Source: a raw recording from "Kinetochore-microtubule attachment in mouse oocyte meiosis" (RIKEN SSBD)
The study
The authors ask how the stability of kinetochore-microtubule attachments is regulated in space and time during meiosis I in mouse oocytes, looking at Aurora B/C kinases, the phosphatase PP2A and Cdk1.

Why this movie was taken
It is one of several similar recordings in which a different PP2A regulatory subunit (PR72, B55 or B56), fused to three mEGFPs, is expressed in an oocyte, apparently so that their distributions can be compared. Here it is PR72 ("B2alpha" in the file name). Left panel: confocal fluorescence, a maximum projection of 17 planes 1.5 µm apart; green is the fusion, magenta is H2B-mCherry (chromosomes). Right panel: transmitted light, middle plane only. Each panel is 30 µm wide. There are 60 frames, about 15 min apart, from 0 to 887 min; one is missing and black. The meiotic stage at the first frame is not recorded, and no drug treatment is mentioned. Whole-field jumps are probably re-centring. Images are smoothed, with gamma 0.8 and one fixed contrast per channel, so a weak channel can show mostly background; bleaching is uncorrected. The projection hides depth.

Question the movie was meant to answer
Where is the PR72 fusion relative to the chromosomes, and does its distribution change over time?

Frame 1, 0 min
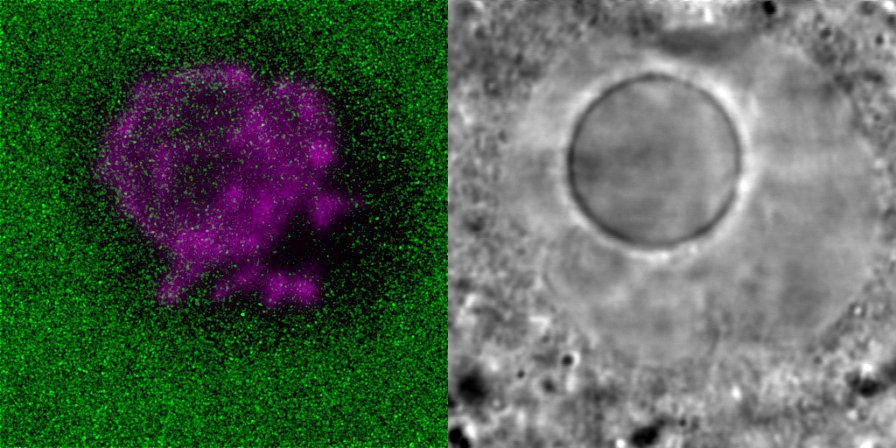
This is the central part of a mouse oocyte still in prophase I, with its large nucleus, the germinal vesicle, intact. The oocyte holds this arrest while Cdk1 activity is low. When Cdk1 rises, the envelope breaks down, the chromosomes condense as bivalents, and a spindle forms and captures their kinetochores. In this system Aurora B/C kinases loosen kinetochore-microtubule attachments by phosphorylating kinetochore proteins, and PP2A opposes them. PP2A's regulatory subunits help decide where it acts; B56, for example, is known to be recruited to centromeres and kinetochores. The recording asks whether PR72 goes there too, or stays elsewhere.

The transmitted-light plane shows smooth nucleoplasm, about 23 µm across, bounded by granular cytoplasm and holding one nucleolus of roughly 11 µm. H2B-mCherry marks chromatin wrapped around the nucleolus and extending as clumps into the nucleoplasm, not yet separate bivalents. The PR72 fusion fills the cytoplasm and is largely kept out of the nucleus, with no enrichment on chromatin, so the envelope is still a working barrier. The sparse grains over the chromatin could be noise or cytoplasm above or below it, since the projection merges depths. With no spindle or assembled attachments yet, this is the baseline before PR72 can mix freely with the chromosomes.

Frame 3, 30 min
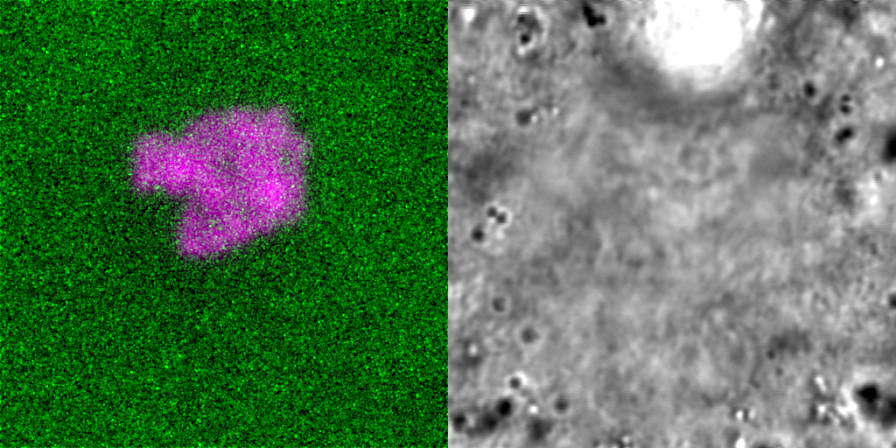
The oocyte has left prophase arrest: its germinal vesicle broke down between 15 and 30 min. At 15 min the nucleolus was intact and PR72 was still largely excluded, although the nuclear edge already looked less regular. By 30 min the nucleolus and the smooth nuclear outline are gone, and PR72 over the chromatin has jumped from about a quarter to about three quarters of the cytoplasmic level, so the barrier to the fusion has failed. A shallow dip remains there, either because chromatin takes up volume or because mixing is not complete. Rising Cdk1 activity probably drove the breakdown by phosphorylating lamins, nuclear pore and nucleolar proteins. Large granules have mostly not yet entered the cleared region, as if soluble protein mixes faster than organelles move in.

The chromatin has drawn together from about 18 to 12 µm across, and H2B-mCherry is brighter, consistent with condensation and crowding of the bivalents, which are not yet resolvable. PR72 now has access to the chromosomes but forms no distinct spots on them, so access alone has not produced visible kinetochore-like enrichment. Any early microtubules are unlabelled.

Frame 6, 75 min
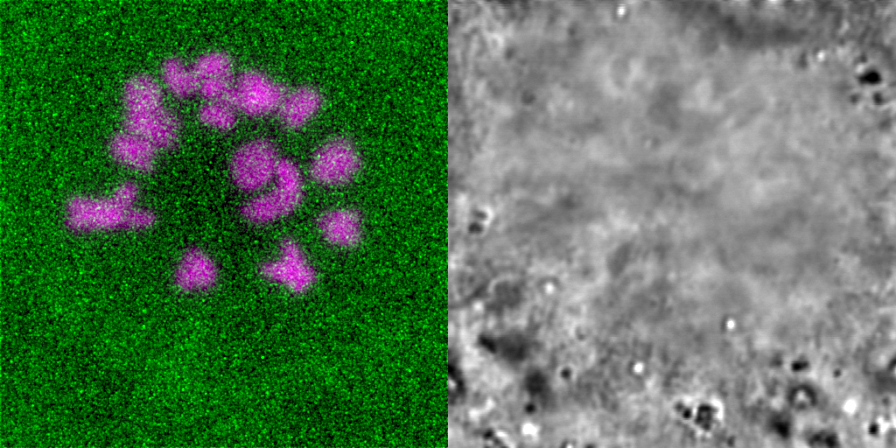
The oocyte is in early prometaphase I: its condensed bivalents have come apart and moved outward, probably pushed by a microtubule mass growing among them. The compact chromatin became lobed by 45 min, opened into an arc of distinct bodies by 60 min, and now forms an open ring spanning about 20 by 16 µm, up from 12 µm. Fewer than the expected 20 bivalents can be counted because several touch or overlap in projection. In mouse oocytes, bivalents are known to gather around the early spindle as a belt before most make stable end-on attachments.

PR72 is dimmer in the space the bivalents enclose, at about 0.7 of the level around them. A shallower dip, about three quarters, already lay over the compact chromatin at 30-45 min, so what has changed is mainly its width: it now covers open space between bivalents, not just chromatin. Nuclear envelope is unlikely to hold PR72 out there, since most of the difference disappeared at breakdown. Dense microtubules and associated material may exclude the fusion, although the spindle is unlabelled. PR72 forms no kinetochore-like spots even on well-separated bivalents, so here it looks cytoplasmic rather than chromosome-targeted.

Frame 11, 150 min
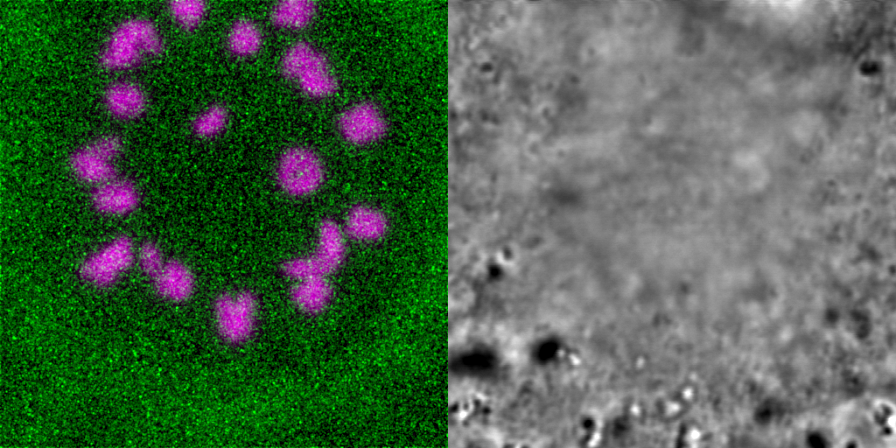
The bivalents have finished spreading into a prometaphase belt around what is probably a growing microtubule mass, about two hours after nuclear breakdown. H2B-mCherry shows clusters separating gradually: the ring widened to about 21 µm across and at least 23 µm along its longer dimension, which runs out of the field. A curved bivalent inside the ring had joined its rim by 135 min, while its rounder neighbour, whose chromatin briefly showed a central hole, stayed just inside. Because few bivalents project inside the ring, this is probably a belt viewed roughly along the spindle axis rather than a full spherical shell, though the unlabelled spindle leaves that uncertain.

PR72 is becoming organised around the spindle. Its dim zone expanded with the ring and reaches slightly beyond it, falling to about 0.6 of the brightest cytoplasm. That brightest cytoplasm is now a band 4-8 µm outside the bivalents, growing since about 105 min, and farther out PR72 drops again to about three quarters, where it had been even at 30 min. Organelles are known to collect around the oocyte spindle, ER vesicles within a mitochondrial layer (PMC6959240), so PR72 may follow them or fill the fluid space they leave. Even on isolated bivalents PR72 makes no paired spots, so visible kinetochore recruitment has still not followed as the belt formed.

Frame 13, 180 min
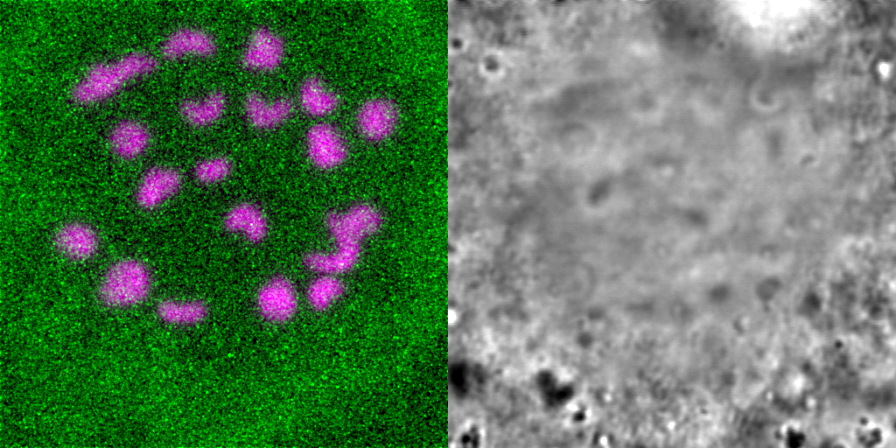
The bivalents are rearranging within the prometaphase array instead of spreading further, while still probably being moved by microtubules and changing attachments. The whole array now fits in view at about 23 by 20 µm, similar to before, but about five bivalents project inside its outline, up from two at 150 min. One already lay well inside the lower rim at 165 min, and by 180 min two bent ones lay inside the upper rim. The belt may be tilting, or some bivalents may be moving inward or over the spindle's surface; the projection cannot separate these. The note at 150 min favoured an end-on belt, which now looks less secure. No metaphase plate has formed.

PR72 keeps its layout: low among the bivalents, highest in the band 4-8 µm outside them, and lower again beyond. The fusion looks brighter everywhere than at 150 min, but relative to the band its level among the bivalents hardly changed, from about 0.58 to 0.64, so there is no clear refilling of the spindle region. It still forms no paired spots on bivalents, so the moving bivalents give no sign of kinetochore recruitment.

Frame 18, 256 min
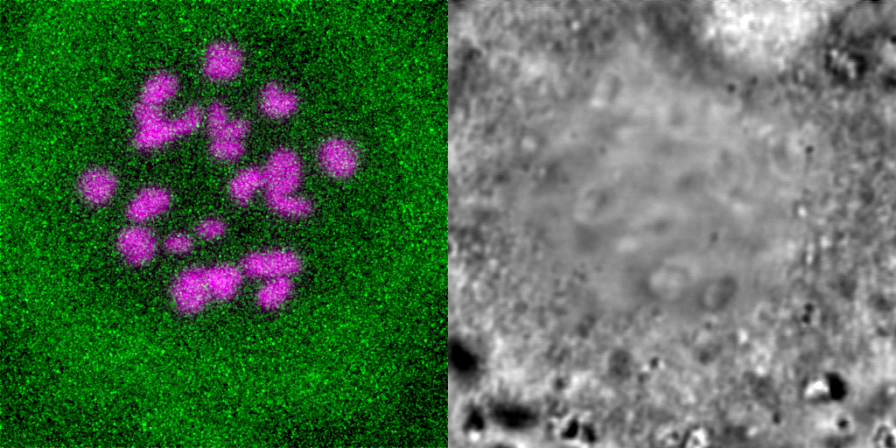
The bivalents are drawing into a smaller array, probably as microtubules reshape the spindle and reposition them toward alignment. The array was still about 23 µm wide at 195 min, narrowed to about 16 µm by 241 min, then widened to 19 µm as one edge bivalent moved outward, so positions are still being adjusted. Its other dimension shrank only from 20 to 18 µm. Bivalents are now scattered through the interior, so the end-on belt favoured at 150 min no longer describes the array; a forming plate seen face-on or a tilted spindle would both fit.

One small bar-shaped body near the rim resolved into two lobes by 195 min and moved inward; the lobes now lie about 2.3 µm apart. They may be homologs under tension, although a separated pair is possible. This is not anaphase, since the others show no coordinated separation.

Granules have closed in around a smaller smooth zone, and PR72's dim zone has shrunk with it, now at about half the level of the bright band outside. That band has drawn inward too and almost encircles the spindle region as a shell, with dimmer cytoplasm more than about 10 µm out. PR72 is therefore concentrating in perispindle cytoplasm as well as being kept out of the spindle region. It still forms no kinetochore-like spots.

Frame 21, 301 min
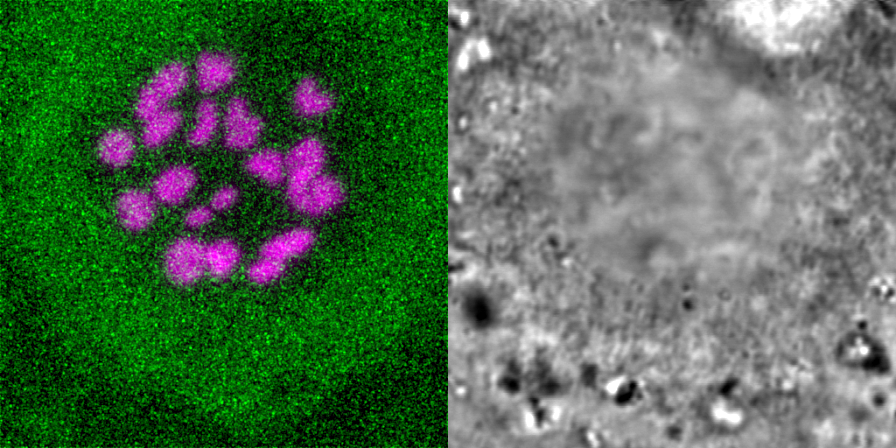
The oocyte is still in prometaphase I, and its bivalents keep packing more tightly, probably as microtubules continue to align them and shape the spindle. The array shrank from about 19 by 18 to 17 by 16 µm. Edge bivalents on opposite sides came closer to the rest, although one two-lobed bivalent stayed as an outlier. Inside, neighbours that seemed joined in a bent chain at 271 min were separate by 286 min, so that contact was probably projection overlap or a brief touch. The bivalents still form no narrow plate, though a plate viewed face-on would look spread like this.

The two small lobes turned and moved together, staying 2.1-2.3 µm apart. Independent chromosomes would be expected to drift, so this favours linked homologs under tension.

PR72 remains low among the bivalents, but its dim zone now also reaches past them toward the outlier, perhaps with an unseen part of the spindle. It is also dim near distant large granules, so low signal alone does not identify the spindle. No kinetochore-like spots appear.

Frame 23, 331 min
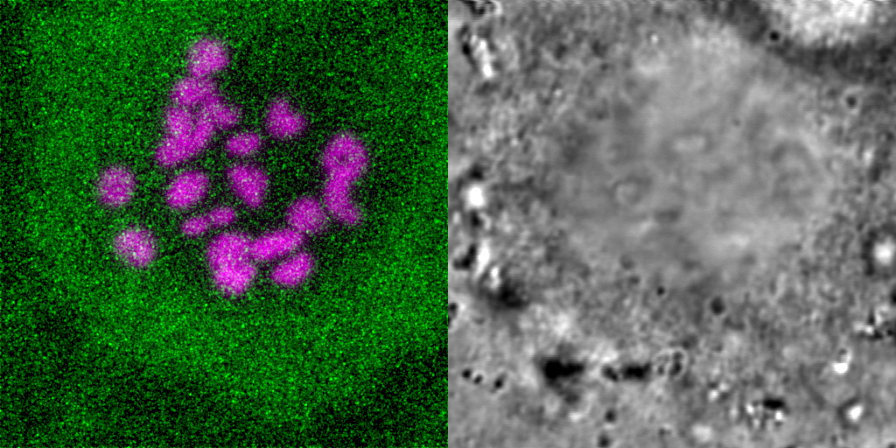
The oocyte remains in prometaphase I, with its bivalents still being repositioned, probably by microtubules pulling and pushing while attachments are corrected. The tighter packing noted at 301 min did not continue: the array widened to about 18 by 17 µm, mainly as a joined pair at one edge moved outward by 331 min. The former outlier has meanwhile moved inward, and bivalents along the opposite edge have crowded into a column. Two edge bivalents slid together along the rim by about 2.5 µm, 4-5 µm apart throughout, so part of the array may be turning. Projection could also make a tilting spindle look this way.

The two small lobes drew closer, from about 2.1 to 1.8 µm, and are now bridged by H2B-mCherry signal. This strengthens the case for linked homologs, perhaps under less tension or seen more obliquely.

PR72 is still low throughout the smooth, granule-poor spindle region. It forms no paired spots on bivalents, so attachment remodelling proceeds without visible kinetochore recruitment.

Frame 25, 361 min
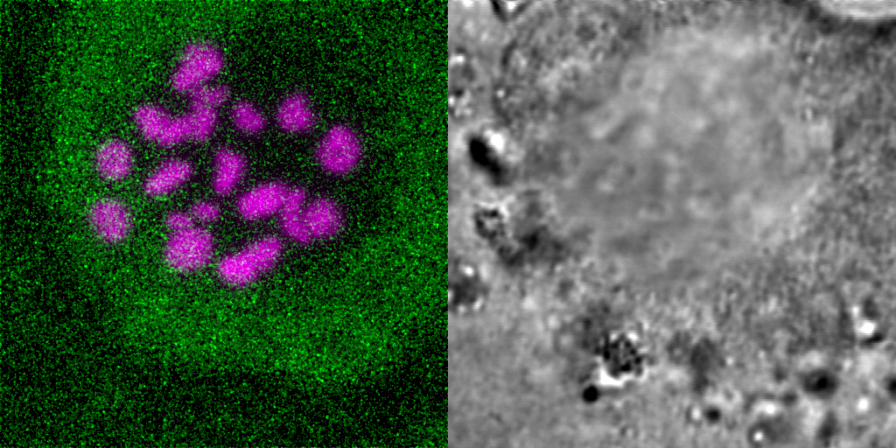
The oocyte has held its bivalents in a prometaphase-like array for another 30 min. The array widened briefly to about 20 µm at 346 min and returned to about 18 by 16 µm, while individual bivalents changed position, probably as microtubules keep pulling and pushing on them. The column crowded along one edge opened into two clusters by 346 min, then partly touched again. Near the opposite edge, an elongated and a round bivalent appear to have traded places, although each turning in place could look the same. The rim pair stayed 4-4.4 µm apart but tilted one way and back, which weakens the 331 min idea of a sustained turn.

The two small lobes separated from 1.8 to about 2.2 µm, then returned to about 1.8 µm. This breathing fits linked homologs under fluctuating tension, though tilting could shorten the projected distance.

PR72 remains low in the smooth spindle region and stronger in a shell of fine-grained cytoplasm around it, now with a sharp outer edge beyond which it falls to about half. It makes no kinetochore-like spots.

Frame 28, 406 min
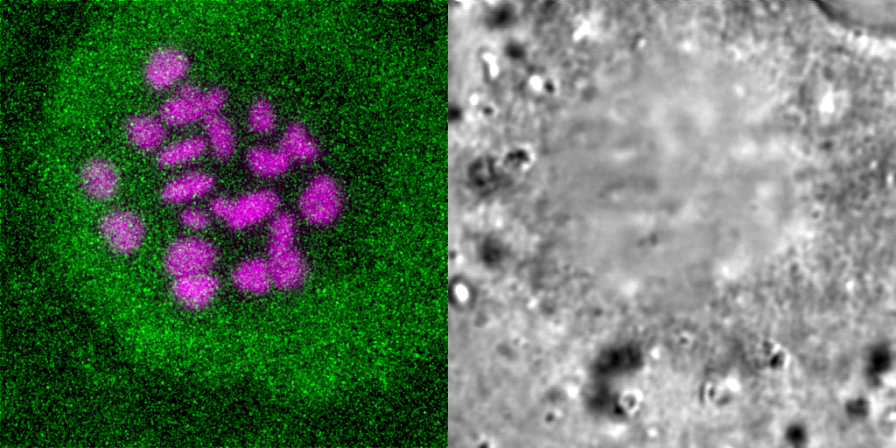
The oocyte remains in prometaphase I, but its bivalents may be starting to share a spindle axis, as bi-orientation would produce. One inner bivalent turned stepwise through roughly 60° or more, moved outward and met an edge neighbour. By 406 min, at least four elongated inner bivalents lie roughly parallel, perhaps stretched by pulling on homologous kinetochores. Others still point elsewhere or look round, and the array remains about 18 by 18 µm, with no narrow plate.

An elongated rim body resolved into two similar masses whose centres moved from about 2 to 4 µm apart. They were probably overlapping bivalents, though homolog separation cannot be excluded; no coordinated anaphase accompanies it.

The two small lobes lost their visible bridge at about 2.5 µm, then returned to about 1.9 µm and shifted together against a larger bivalent, still favouring linked homologs. PR72 remains low among the bivalents, without paired spots, so no kinetochore recruitment accompanies this partial ordering.

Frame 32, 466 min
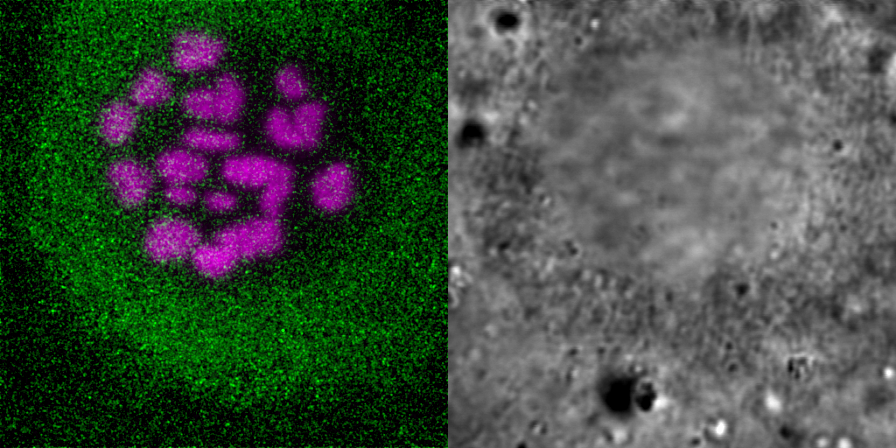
The oocyte remains in prometaphase I, but the partial ordering seen at 406 min has persisted. Three elongated inner bivalents and the two small lobes turned together by about 25° over the hour and stayed roughly parallel, as expected if they share a spindle axis and their homologs are pulled toward opposite poles. Some rim bivalents shifted in the same sense by less, so the spindle itself may be turning. Other bivalents remain round or cross-oriented, and the array stays about 17 µm across, so no narrow plate has formed.

The two small lobes held at about 2 µm until 451 min, then reached about 2.7 µm, their widest spacing so far, along the shared axis. Higher tension on linked homologs is likely, though separation is possible. The rim pair stayed about 4 µm apart, favouring two neighbouring bivalents.

PR72 remains low in the smooth spindle region. Its grains over the rim bivalents resemble cytoplasm above or below, and no paired spots appear.

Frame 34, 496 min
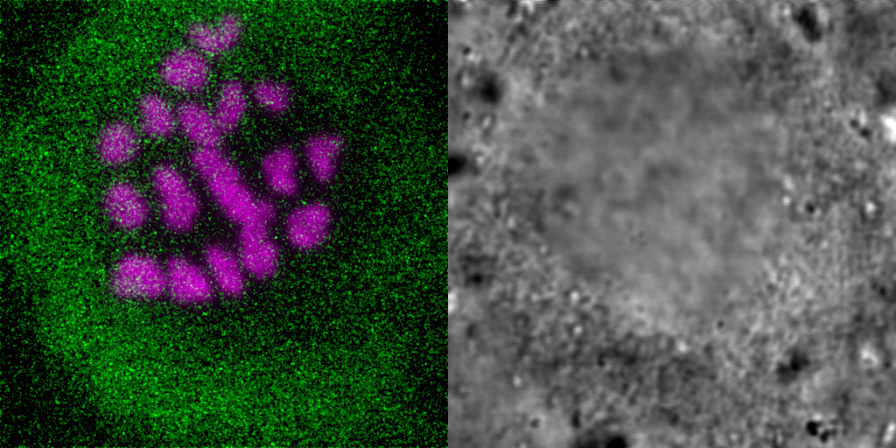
The oocyte remains in prometaphase I, and its bivalents are reorienting faster, probably as microtubules turn or tilt the spindle. The inner elongated bivalents turned by about 25° over the previous hour; now most swing roughly 50-60° in 30 min, mainly after 481 min, and several stay near-parallel. Rim bivalents shift much less, so simple rotation of the whole array is unlikely. Tilting of a spindle seen nearly end-on, or independent turning, would fit better. The array lengthens from about 17 to 19 µm as bodies at its upper edge separate, and the smooth zone lengthens with it.

The two small lobes reached nearly 4 µm apart at 481 min and can no longer be identified as a pair, so my linked-homolog reading is less secure. Roughly 18 bodies are countable, without the doubling expected at anaphase.

PR72 remains low among the bivalents. Even the newly isolated ones carry no paired spots, so reorientation proceeds without visible kinetochore recruitment.

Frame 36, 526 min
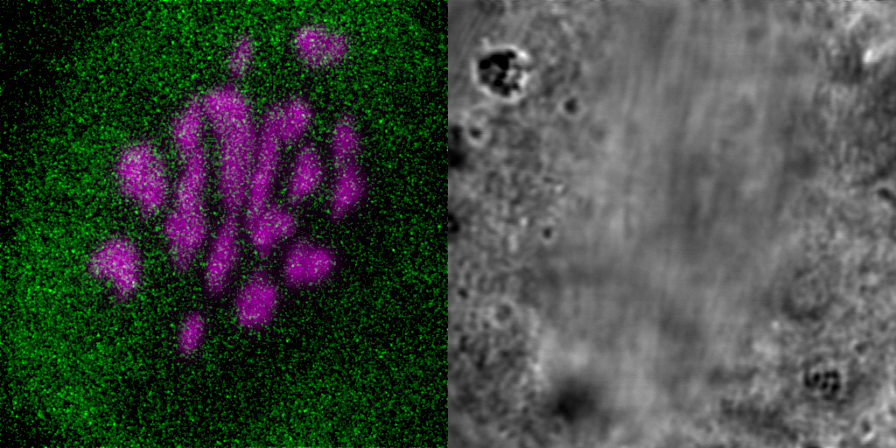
The oocyte's spindle now probably lies closer to the image plane, and its bivalents are being stretched along it. Fine striations, faint at 511 min and running the length of the smooth zone at 526 min, are the first direct sign of spindle fibres in this movie. Inner bivalents turned toward that axis by 511 min, then became long and narrow parallel to the fibres, as expected when homologs are pulled toward opposite poles; the longest bodies are probably several overlapping bivalents. The smooth zone lengthened from about 19 µm to nearly the full 30 µm field, which supports the tilting suspected at 496 min, though the spindle may also have elongated.

Alignment is incomplete: some bodies lie far along the axis, including a small one at either end, which could be unaligned bivalents or separated homologs. Without two separating chromosome groups, anaphase is not established.

PR72's perispindle shell is opening as the spindle lengthens through it: by 526 min it is bright mainly along one flank. Averaged over the bivalent array PR72 is less depleted, about 0.8 of the brightest surround against 0.5 at 496 min, partly because the shell itself has dimmed. It forms no paired spots, so even strong stretching brings no visible kinetochore recruitment.

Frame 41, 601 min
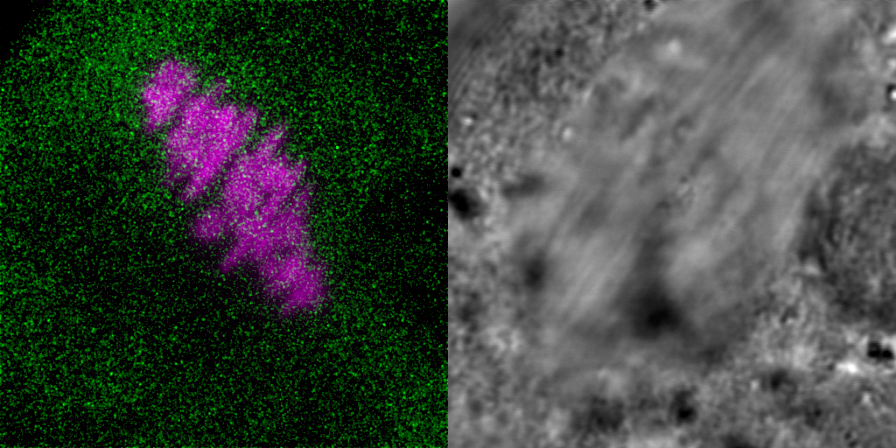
The oocyte has probably reached metaphase I: its bivalents have congressed into a plate seen edge-on, across a spindle whose fibres have turned only about 20-25° since 526 min. Bivalents bunched and turned with the fibres by 541-556 min, but long ones still crossed much of the band at 586 min. By 601 min, H2B-mCherry forms a ragged plate about 19 µm long and 7 µm thick, its fingers pointing along the fibres. Balanced pulling on linked homologs would produce this. The narrow gaps also run along the fibres, so they separate neighbouring bivalents, not anaphase groups.

A small body lay far toward one pole at 571 min and is now unseen; it may have joined the plate or left the field. The far-lying bodies at 526 min now look more like late-aligning bivalents than separated homologs.

The oocyte surface has entered the field since 541 min, about 9 µm from the nearest chromatin, so the spindle probably lies nearer the cortex, as in migration before polar body formation. A large sphere beside the spindle, probably a vacuole, has been in view since 556 min.

PR72's perispindle shell is lost by 541-556 min, leaving its strongest signal between one end of the plate and the oocyte surface. It makes no paired spots, so alignment brings no visible kinetochore recruitment.

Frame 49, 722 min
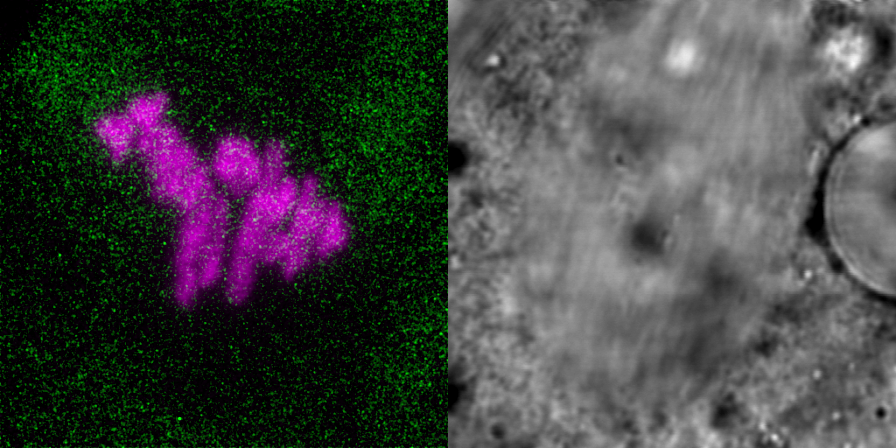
The oocyte has not entered anaphase about 11.5 h after nuclear breakdown, and its plate has become less orderly, so the metaphase I alignment I inferred at 601 min was incomplete or not held. The body of the plate turned by roughly 25° with the spindle fibres, mostly by 661 min, and kept a thickness of about 7 µm. Individual bodies, however, left it repeatedly. At 631 min, H2B-mCherry shows a small body well clear of the plate toward one pole; at 646 min that one is no longer separate and another stands off toward the opposite pole; at 707 min a body lies beyond the tip of a long bivalent on the first side. By 722 min, several long bivalents reach that way and the full span along the fibres is about 14 µm, up from about 10.5. Strong or unbalanced pulling on linked homologs would explain this, perhaps with overlap in projection; two separating groups never appear. Unsatisfied attachments may be keeping the checkpoint active, though expression or imaging stress could also delay anaphase.

The sphere beside the spindle, in view since 556 min, now has a smooth interior and sharp border about 12 µm wide; it looked textured until about 661 min, so focus has probably changed more than the vacuole itself.

PR72 still forms no paired spots. Its peripheral signal was still clear at 661 min and has since dimmed, possibly through bleaching, so that is not good evidence of redistribution.

